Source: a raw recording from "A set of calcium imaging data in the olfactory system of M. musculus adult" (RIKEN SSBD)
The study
In vivo two-photon GCaMP imaging of the adult mouse olfactory system, from sensory neurons to mitral/tufted cells, comparing activity during nasal airflow (natural breathing, artificial sniffing or continuous flow) and during odors at several dilutions.

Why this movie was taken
It is one trial of a guaiacol and acetophenone series given with periodic or continuous airflow. Here the labels suggest guaiacol 1:1000 with continuous airflow in place of sniff pulses; the odor itself may be pulsed. The tissue is olfactory bulb, mitral/tufted cells (dendrites in glomeruli, inferred); GCaMP variant not recorded. Both panels show the same 509 x 24 µm strip, 0.66 µm per pixel. Top: gray fluorescence, lightly smoothed. Bottom: dF/F against the 47-52 s mean, 4 µm blur: black no change, red +30%, yellow +80%, white +150% or more, blue -25%, cyan -50%. Frames are 0.106 s apart (each the mean of 3 scans), covering 47.0-68.8 s of a 76 s recording. Odor time is not recorded; onset near 54 s is inferred from other sampled trials of the series. No motion or bleaching correction; detector offset not subtracted. It was not chosen for what it shows and may be uneventful.

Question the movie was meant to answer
Does fluorescence in this strip change around the odor period under continuous airflow, and if so where, when and in which direction?

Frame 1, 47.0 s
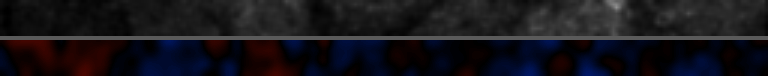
Mitral and tufted cells, the output neurons of the olfactory bulb, are at rest here before the inferred odor onset. Each sends an apical dendrite into a glomerulus, where axons of sensory neurons sharing one odorant receptor release glutamate onto it. Depolarization and spikes let calcium in, and GCaMP reports that rise with a lag, while periglomerular and other inhibitory interneurons can push activity below rest. The brighter, finely mottled patches separated by darker gaps are probably neighboring glomerular tufts cut by this narrow strip, though resting brightness also depends on GCaMP expression.

In other work, sensory neurons respond to airflow pressure as well as odorants, so sniffing gives the bulb a rhythmic drive. Continuous flow should remove much of that rhythm, and the trial asks how the dendrites respond to guaiacol without it.

For now no tuft stands out as strongly active. Modest rises above the baseline mean, broadest in the dim tissue near one end and in one brighter patch, sit among equally modest dips. Because this frame belongs to its own baseline, these are probably spontaneous fluctuations plus photon noise, which dim tissue exaggerates; a single frame cannot separate them or reveal any residual rhythm.

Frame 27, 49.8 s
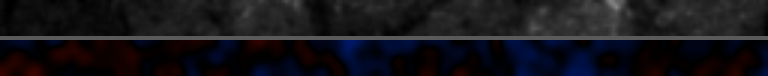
The mitral and tufted dendrites are still at rest on average, but their resting activity fluctuates tuft by tuft. Two neighboring tufts in the middle of the strip brightened almost together, by about 10-15%, at 47.4-47.6 s. One of them then fell below its mean by 48.0 s, shared a broader weak rise near 48.4 s, and dipped about 10% near 49.3 s while the brightest tuft farther along rose slightly; its partner had brightened alone, by about 12%, at 48.9 s. By 49.8 s only weak, mixed deviations remain.

Because several of these swings fill a whole patch and stop near its borders, I would revise the earlier emphasis on photon noise: part of this is probably spontaneous dendritic calcium, shared by sister cells that receive the same sensory axons. Residual drive from breathing or airflow could contribute, though no regular rhythm is established, and slight tissue movement could mimic some of it. Nothing persists, so these swings set the background that any odor response must exceed.

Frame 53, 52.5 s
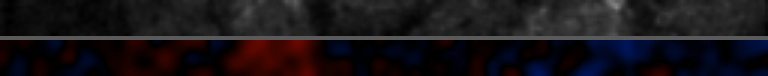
The mitral and tufted dendrites are still fluctuating one tuft at a time, with no sustained response before the inferred odor onset. The brightest tuft rose about 10% at 50.1-50.2 s, fell below its mean by 50.7 s and to about -10% at 51.1 s, rose slightly at 51.6 s, dipped again at 52.0 s and has returned near its mean. Another tuft, beside a dark gap, fills with a rise of roughly 10% at 52.4-52.5 s, while its neighbor across the gap, low at 51.6 s and raised from 52.1 to 52.4 s, is already near baseline.

No shared airflow rhythm drives these swings. In the companion periodic-airflow trial the same resting tufts rise and fall together every 0.6 s, by up to 20% either way, as sensory neurons sense each pulse of air; here that rhythm is missing, as continuous flow should make it. What remains is probably spontaneous sensory input that each glomerulus passes to its sister cells, though local tissue movement is possible. The dips need not mean inhibition: the reference mean includes the rises, so a tuft falls below it simply by being quiet.

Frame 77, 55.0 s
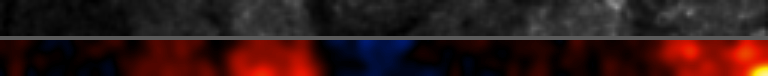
Mitral and tufted dendrites in the tuft at one end of the strip have probably begun responding to the odor. That tuft, near baseline until 54.9 s, rises roughly 20-25% by 55.0 s, three times its largest resting swing, and a small spot at its edge exceeds 80%. Bright points appear within it, perhaps dendrites or a nearby cell body with larger calcium rises. Landmarks in other tufts stay put, so tissue movement is an unlikely cause. About 1 s after the inferred onset, the timing fits odor arrival, receptor transduction and GCaMP lag, but persistence is needed to confirm it.

The tuft beside the dark gap also rises, from about -7% at 54.6 s through +9% at 54.8 s to +20%. This is less convincing: it reached +15% at rest, and its neighbor across the gap reached a similar level briefly at 52.9 s, before the inferred onset. That neighbor is now slightly below baseline, possibly through lateral inhibition, but it dipped more at 54.2 s. The brightest tuft barely changes, so the response is selective so far.

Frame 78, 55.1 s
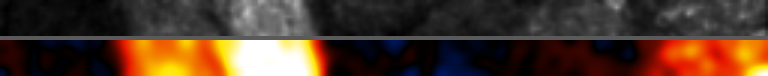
Mitral and tufted dendrites in the tuft beside the dark gap are now strongly active. Their GCaMP signal jumps from about +20% to roughly +150% within 0.1 s, filling the tuft and stopping at the gap. This far exceeds any earlier swing, so I was too cautious: its rise at 55.0 s was probably the start of an odor response.

The dimmer tuft on its other side climbs to roughly 60%, with a less active seam between them, which fits two separate glomeruli. The end tuft nearly doubles its rise, from about 22% to 40%, so its early response was real.

So sudden a rise across a whole tuft suggests that sister cells fire together. In other work, glutamate spillover, gap junctions and external tufted cells synchronize and amplify shared sensory input; that is probably happening here. Tufts between the two active zones stay near baseline, which argues against a field-wide artifact. The neighbor's dip across the gap has largely faded, weakening the case for lateral inhibition.

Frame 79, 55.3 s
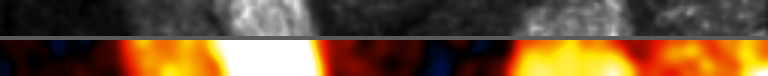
Mitral and tufted dendrites in another glomerular tuft, the one bordering the end tuft, have now joined the response. GCaMP there climbs from barely above baseline to roughly 80-100% in about 0.1 s, far more than any resting swing. The same bright points stay in place and intensify, so calcium entry explains this better than tissue movement. The rise fills the tuft, and a less active seam separates it from the end tuft, suggesting a separate glomerulus rather than activity spreading across the border.

This tuft was quiet when I called the response selective; it was simply later. Glomeruli in other work differ in latency because receptors differ in odor sensitivity, and local inhibition can also delay firing. Either could be acting here.

The tuft beside the dark gap stays at or above +150%, and its dimmer partner and the end tuft remain raised. Across the gap, the neighbor shows only a weak rise, and nearby dips are no larger than before, so clear suppression is still not evident.

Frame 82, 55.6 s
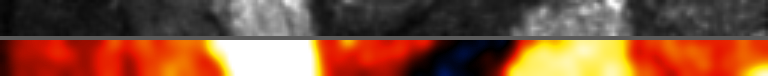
The mitral and tufted dendrites are no longer responding in unison: some tufts have passed a first peak while others are only now rising. The tuft bordering the end tuft climbed to at least +150% by 55.4 s, held to 55.5 s, then fell to roughly +110%. The end tuft and the dimmer partner tuft peaked near +80% around 55.4 s and fell to about 40%. The tuft beside the dark gap stays above the ceiling of the dF/F display, but its raw fluorescence has also dropped, from roughly +270% at 55.4 s to +215%. So the driven tufts are all falling together, which suggests firing fell sharply after an initial burst, probably through glomerular inhibition or fading sensory drive.

Meanwhile, the dim tissue at the opposite end climbs from 55.5 s to about +25%, and the neighbor across the gap reaches about +30%. Scattered light from active tufts should have appeared with their peaks, so this is probably later activity. Percentages in such dim tissue understate the change, because the detector offset inflates its baseline. A narrow zone between active tufts stays slightly below baseline; this could be weak inhibition, but remains within resting swings.

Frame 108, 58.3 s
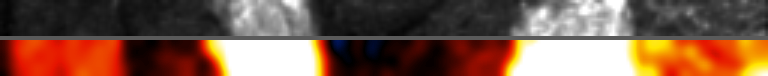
Mitral and tufted cells now follow a regular beat of about 0.6 s, so their odor drive is pulsed. The two strongest tufts peak together near 55.9, 56.5, 57.1, 57.7 and 58.3 s, reaching roughly +200-275% in raw fluorescence, and sink to about +80-130% between. I read the first drop too much as the end of a burst; it was the first trough. The end tuft keeps time with them, between roughly 10% and 70%, while the dimmer partner falls from its large first response to small pulses of 10-20%. This beat equals the artificial sniff cycle and was absent from the resting tufts, so it probably came with pulses of odor in the steady airstream.

The dim tissue at the opposite end builds up over successive pulses to about 60-65%, stops at a seam, and peaks about 0.2 s after the others, a third of a cycle late. Its glomerulus probably receives slower sensory input or is delayed by inhibition; in other work, glutamate input to different glomeruli differs in latency and duration (PMC8059884).

The neighbor across the gap answers only the first pulse, then sits about 5% below baseline until a brief +10% near 58.1 s. Weak lateral inhibition is possible, but the dip is shallow.

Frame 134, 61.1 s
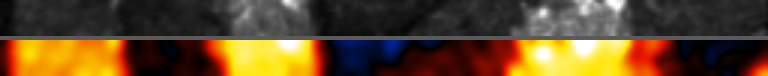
Mitral and tufted cells in the three active glomeruli keep rising and falling together every 0.6 s, with further surges near 58.9, 59.5, 60.1 and 60.7 s. The tuft beside the dark gap swings between roughly +90-100% and +220-240%, and the one bordering the end tuft between about 105-160% and 200%. The end tuft follows more weakly, from about 35% down to near baseline, and its peaks shrink across pulses, as adaptation would make them. Separate glomeruli locked to one steady beat point to common sensory drive, probably pulsed odor. Recurrent inhibition may deepen the troughs but is unlikely to set so exact a shared period.

The slower glomerulus at the opposite end is out of step on every cycle: it reaches about 65% as the others near their troughs and falls to about 40-45% as they surge. This lag of roughly a third of a cycle could come from delayed sensory input or from inhibition during the others' surges; scattered light could not produce it.

The neighbor across the gap stays about 5% below baseline near the gap for most of this time, no deeper than resting dips but longer. Lateral inhibition is possible; so is reduced sensory input, which accompanies most suppressed mitral and tufted responses in other work (PMC8059884).

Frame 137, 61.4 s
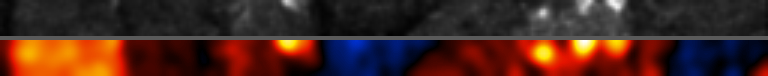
Mitral and tufted dendrites in the two strongest glomeruli abruptly lose their calcium signal. Both tufts fall together from roughly +100% at 61.1 s to about +15-35% by 61.4 s, below all their earlier troughs. They last surged near 60.7 s, so the next surge was due near 61.3 s and did not come. With GCaMP lag, firing must have nearly stopped, and a missed beat in both glomeruli suggests loss of shared sensory drive, probably odor offset.

Small bright spots within these tufts stay in place and decline more slowly, remaining near +70-85%. They are probably cell bodies or thick dendrites, which clear calcium more slowly than fine branches, or cells still firing.

The neighbor across the gap deepens to about 10% below baseline, and the end tuft now dips slightly too, consistent with inhibition outlasting excitation or lowered sensory input, though both dips are within resting swings. The slower glomerulus at the opposite end eases only from about 65% to 50%; it usually lags the others, but it is not collapsing with them.

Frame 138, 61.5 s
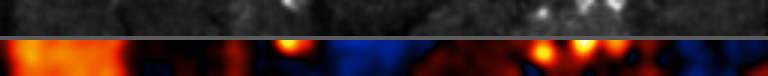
Mitral and tufted dendrites in the two strongest glomeruli have now almost returned to rest. In the tuft beside the dark gap, fine tissue falls from about +15% to near baseline within 0.1 s. The tissue between the bright points of the tuft bordering the end tuft does much the same, from about 25% to 10%. This reaches well below every earlier trough and well past the moment when the next 0.6 s surge was due, so loss of sensory drive, probably at odor offset, becomes more likely.

The small bright spots stay in place and shrink only slightly, many still near +60-70%. They probably clear calcium slowly, as cell bodies or thick dendrites would.

The slower glomerulus at the opposite end remains near +50%, so its cells are probably still driven or are decaying slowly. The neighbor across the gap stays low without deepening, and the end tuft's slight dip is unchanged, so inhibition shows no clear growth after the others fall silent.

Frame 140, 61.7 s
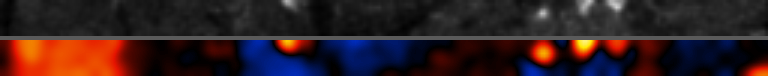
Mitral and tufted dendrites in the tuft beside the dark gap are beginning to pass below rest. Calcium there falls from near baseline to about 10% below it by 61.7 s, filling the tuft and stopping at the seam with its dimmer partner. Tissue between the bright points of the other strong tuft is only just reaching baseline. The first tuft's cells may now fire less than their resting rate, through lingering glomerular inhibition, afterhyperpolarization or adapted sensory axons. Resting dips reached this size, so duration matters, and bleaching during strong activity could contribute.

The absence of a rebound further favors odor offset over a trough. The bright points keep shrinking gradually in place, more consistent with slow calcium clearance than renewed firing, and the slower glomerulus at the opposite end eases from about 50% to 40%, so its drive is probably fading too.

The neighbor across the gap stays below baseline but slightly less so, suggesting that its suppression is not deepening alongside the new undershoot.

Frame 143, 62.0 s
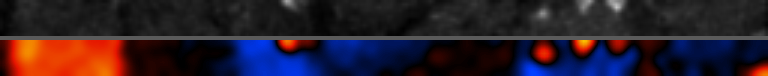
Mitral and tufted dendrites in the two most strongly driven glomeruli sink below rest. The tuft beside the dark gap goes from about 10% to 17% below baseline, mostly by 61.8 s and then more slowly, while the fine tissue between the other tuft's bright points reaches about 10%. The first tuft is now lower than any resting dip and shows no rebound, so the undershoot looks real.

Its greatest depth is where the pulsed surges were largest; the dimmer partner only hovers near baseline. That favors a local aftereffect, probably afterhyperpolarization, feedback inhibition or adapted sensory axons, over inhibition spread evenly across glomeruli. Bleaching could also follow activity, with clearing calcium gradually unmasking it; recovery would argue against it.

The bright points keep fading in place, still without renewed firing; they lose signal with a time constant near 0.5 s, against about 0.3 s in the fine tissue. The slower glomerulus at the opposite end, however, holds around 40-50%, so I was too quick to say its drive was fading. Set against clearance that fast in other tufts, so slight a decline suggests its cells are still firing.

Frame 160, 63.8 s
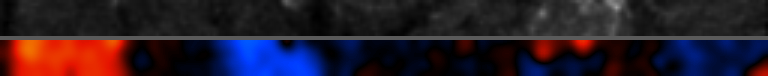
Mitral and tufted dendrites in the two most strongly driven glomeruli now part ways as they come off the odor response. The fine tissue of the tuft bordering the end tuft sinks to about 15-18% below baseline near 62.5 s, then recovers after 63.0 s to within a few percent of baseline by 63.8 s. Its resting drive is probably returning as afterhyperpolarization, inhibition or sensory adaptation wears off; lasting bleaching alone would not reverse like this. The tuft beside the dark gap deepens to about 23% below baseline by 62.3 s and stays there, so prolonged suppression and bleaching both remain possible.

The bright point in that tuft has faded to baseline, while two in the recovering tuft remain raised by about 20-30% at their centers, their fading now much slower. The neighbor across the gap wavers and ends near baseline.

Cells of the slower glomerulus are still active. Their signal swings as a whole, from about 30% at 62.2 s to 50% at 62.6 s, 30% at 63.0 s and about 40% at 63.2 and 63.7 s. Rises like these need fresh calcium entry, so slow clearance cannot be the whole explanation, and neighboring tufts do not share them, as a movement artifact would require.

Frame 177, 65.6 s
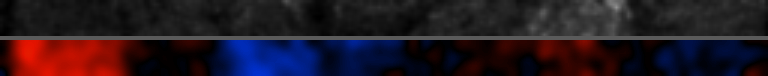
Mitral and tufted cells are settling back toward fluctuating resting activity, but unevenly. Fine tissue in the tuft bordering the end tuft wavers between baseline and about -10%, then rises to roughly 5% above baseline at 65.6 s, while the tuft beside the dark gap lifts from about -23% to -15%. Spontaneous sensory input or brief relief from inhibition could drive both, but one frame cannot establish recovery. If the lift persists, bleaching cannot explain the whole undershoot.

The recovering tuft's two bright points fade to about +15% before blending into its general rise. The neighbor across the gap swings between baseline and about -10%, so its earlier return does not show that any lateral inhibition had ended. The slower glomerulus at the opposite end declines gradually, fluctuating between about 25% and 35% with low points at 64.1 s and 65.6 s; its cells still fire, but their drive is probably weakening.

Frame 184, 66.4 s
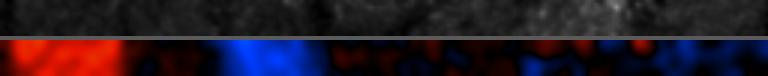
Mitral and tufted dendrites in the slower glomerulus at the opposite end remain active about 5 s after probable odor offset. Their calcium rises from about +24% to +32% by 65.8 s and then fluctuates near 30%. These small swings fit the slow, uneven decline already seen and do not show renewed drive, but tufts that clear calcium within a second could not stay raised this long without continued firing. Lingering odor, slow sensory adaptation or persistent network activity could sustain it.

The two most strongly driven glomeruli lose the lift seen at 65.6 s, so it was only a brief fluctuation. The tuft beside the dark gap sinks from about -15% to -22%, leaving prolonged suppression and bleaching unresolved there. Fine tissue in the tuft bordering the end tuft falls to about 6% below baseline by 66.2 s, and its two points stay slightly raised.

The neighbor across the gap climbs from about -6% to +7% by 65.9 s and mostly stays slightly above baseline. This weakens tissue-wide drift or bleaching, although the rise is within resting swings.

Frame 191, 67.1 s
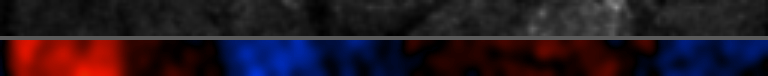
Mitral and tufted dendrites in the two most strongly driven glomeruli lift together again by 67.1 s, much as they did at 65.6 s. The tuft beside the dark gap holds near 20% below baseline until 67.0 s, then rises to about -14%. Fine tissue in the tuft bordering the end tuft goes from slight dips to about 5% above baseline. Shared weak input could cause both lifts, but they are small, two do not make a rhythm, and the last one was brief.

Cells of the slower glomerulus rise to about +37% at 66.7 s, then fall to about +20% by 67.0 s. Tufts elsewhere do not swing this way, so its firing is still waxing and waning on its own, around a falling average.

The neighbor across the gap slips back to about 5% below baseline from 66.6 s, so its recovery did not last. The end tuft stays about 5% below, so mild suppression, drift or bleaching remains possible there.

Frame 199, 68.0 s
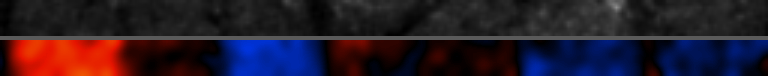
Mitral and tufted dendrites in the two most strongly driven glomeruli quickly lose their shared lift, so again it was a passing fluctuation. Fine tissue in the tuft bordering the end tuft reaches about +8% at 67.2 s, drops slightly below baseline by 67.4 s, and ends near -9%. The tuft beside the dark gap is back near -18% by 67.3 s and mostly stays there, slightly shallower than the -23% it held earlier. A suppressed tuft could recover slowly in this way; a permanently bleached one should not.

The neighbor across the gap mostly stays about 5% below baseline until 67.6 s, then rises to about +5% by 67.8 s and holds at 68.0 s. Spontaneous sensory input or release from inhibition could explain this, but it is within resting swings.

Cells of the slower glomerulus hold about +25-30%, reaching +33% at 68.0 s, so activity probably persists, still without following the other tufts.

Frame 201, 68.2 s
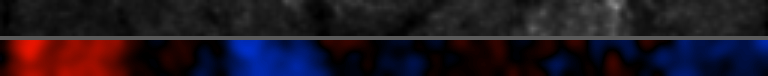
Mitral and tufted dendrites in the slower glomerulus at the opposite end dip once more, to the lowest calcium level since its response developed. It falls from about +33% to +25% by 68.1 s and to near +19% across most of the tuft at 68.2 s, while its outer edge stays near +30%. The drop matches the one just before 67.0 s in size and speed, so by itself it is another of this glomerulus's recurrent swings. Such quick falls show that calcium and GCaMP can clear within a fraction of a second here, so the long aftereffect was probably sustained by firing and not by slow clearance. Fading sensory drive or a burst of inhibition could explain the dip, and an end to the activity is not established.

Meanwhile, fine tissue in the tuft bordering the end tuft returns from about -9% to baseline, and the neighbor across the gap loses its small rise, both within resting swings. The tuft beside the dark gap is near -14%, so its slow lift continues.

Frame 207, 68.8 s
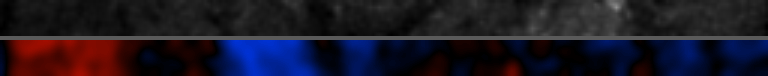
Mitral and tufted dendrites in the slower glomerulus stay quiet for longer this time: calcium drifts from about +20% to +14% without the rebound that followed earlier dips. That supports a real weakening of its lingering drive, though by the end of the movie it has not reached rest.

The tuft beside the dark gap lifts from about -17% to -11% at 68.6 s, then sinks back. Across the last second it averages roughly -15%, against -23% some 5 s before. This partial recovery argues against permanent bleaching as the whole cause and favors suppression that is slowly lifting. Fine tissue in the tuft bordering the end tuft dips to about -8% and recovers without sharing the lift, which weakens my idea of common weak input. The neighbor across the gap slips back to about -5%.

So two glomeruli responded strongly and in step with a 0.6 s beat, and a third responded late in each cycle and outlasted them. The beat came and went with the odor response, even under continuous airflow. About 7 s after probable odor offset, the tuft with the largest surges is still below baseline.

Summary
Mitral and tufted dendrites pool input within glomeruli from sensory axons sharing one receptor, and local interneurons can restrain them; GCaMP reports the resulting calcium. From 47 to 54.6 s, these presumed dendrites fluctuated modestly, tuft by tuft, with no common rhythm. From 55.0 to 55.3 s, the tuft beside the dark gap and the one bordering the end tuft became strongly active, with weaker rises in two adjoining tufts. The strong pair and the end tuft then surged together every 0.6 s, about ten times, with the last peak near 60.7 s; raw fluorescence in the strong pair reached about +200-275% at peaks and mostly fell to +85-150% between. The dimmer partner shrank to small pulses after a large first one, and the neighbor across the gap answered only the first. A slower glomerulus at the opposite end built up from 55.5 s and pulsed about 0.2 s behind the others. When the next surge failed to come, the strong pair fell together between 61.1 and 61.5 s, probably at odor offset, leaving bright points that faded more slowly than the fine tissue. The tuft beside the gap then sank about 23% below baseline and had only partly recovered, to about -15%, by the end, while its strong counterpart undershot briefly and returned to fluctuating near rest. The slower glomerulus declined unevenly from about 65% to 14%.

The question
Partly answered. Fluorescence clearly changes: frames from 55.0 to 55.6 s show large rises confined to particular tufts, far beyond the resting swings of 47.0-54.6 s. They include the strong pair, two weaker neighbors and, later, the opposite-end glomerulus. Decreases are smaller: the neighbor across the gap dips 5-10%, within resting swings, and the tuft with the largest surges stays below baseline from 61.7 to 68.8 s. The percentages are lower limits, especially in dim tissue, because detector offset was not subtracted. Companion trials show what continuous airflow changes: with periodic airflow the resting tufts oscillate every 0.6 s before the odor, and here they do not. The 0.6 s beat during the response therefore probably came with pulses of odor. Linking the response to guaiacol remains an inference, because odor timing was not recorded and there is no odorless-air control.

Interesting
1. The strong pair and the end tuft lock to a 0.6 s beat that appears and vanishes with the response, while the slower glomerulus lags by about a third of a cycle. I am confident of the rhythm and the lag. Pulsed odor is the likely source, but pressure changes at the odor valve could add to it. Blank pulses with valve and flow recordings would separate them; imaging sensory axons would show whether the lag is inherited from sensory input or made by bulb inhibition.

2. The slower glomerulus stays active about 7 s after the strong pair collapses, in swings that no other tuft shares. Fine tissue in the other tufts cleared calcium with a time constant near 0.3 s, so continued firing is likely, perhaps from lingering odor or slow sensory adaptation. A companion guaiacol trial with periodic airflow shows a similar slow decline in this position, which makes focal drift unlikely. Imaging its sensory axons while measuring odor concentration would separate lingering input from bulb activity.

3. The tuft beside the gap, which had the largest surges, shows the deepest, longest undershoot, suggesting suppression through feedback inhibition, afterhyperpolarization or sensory adaptation. Its partial recovery, and the higher resting brightness with which every companion trial begins, argue against permanent bleaching as the whole cause. I am fairly sure of the drop but not of its mechanism. GABA receptor blockade and sensory axon imaging would test inhibition and adaptation.

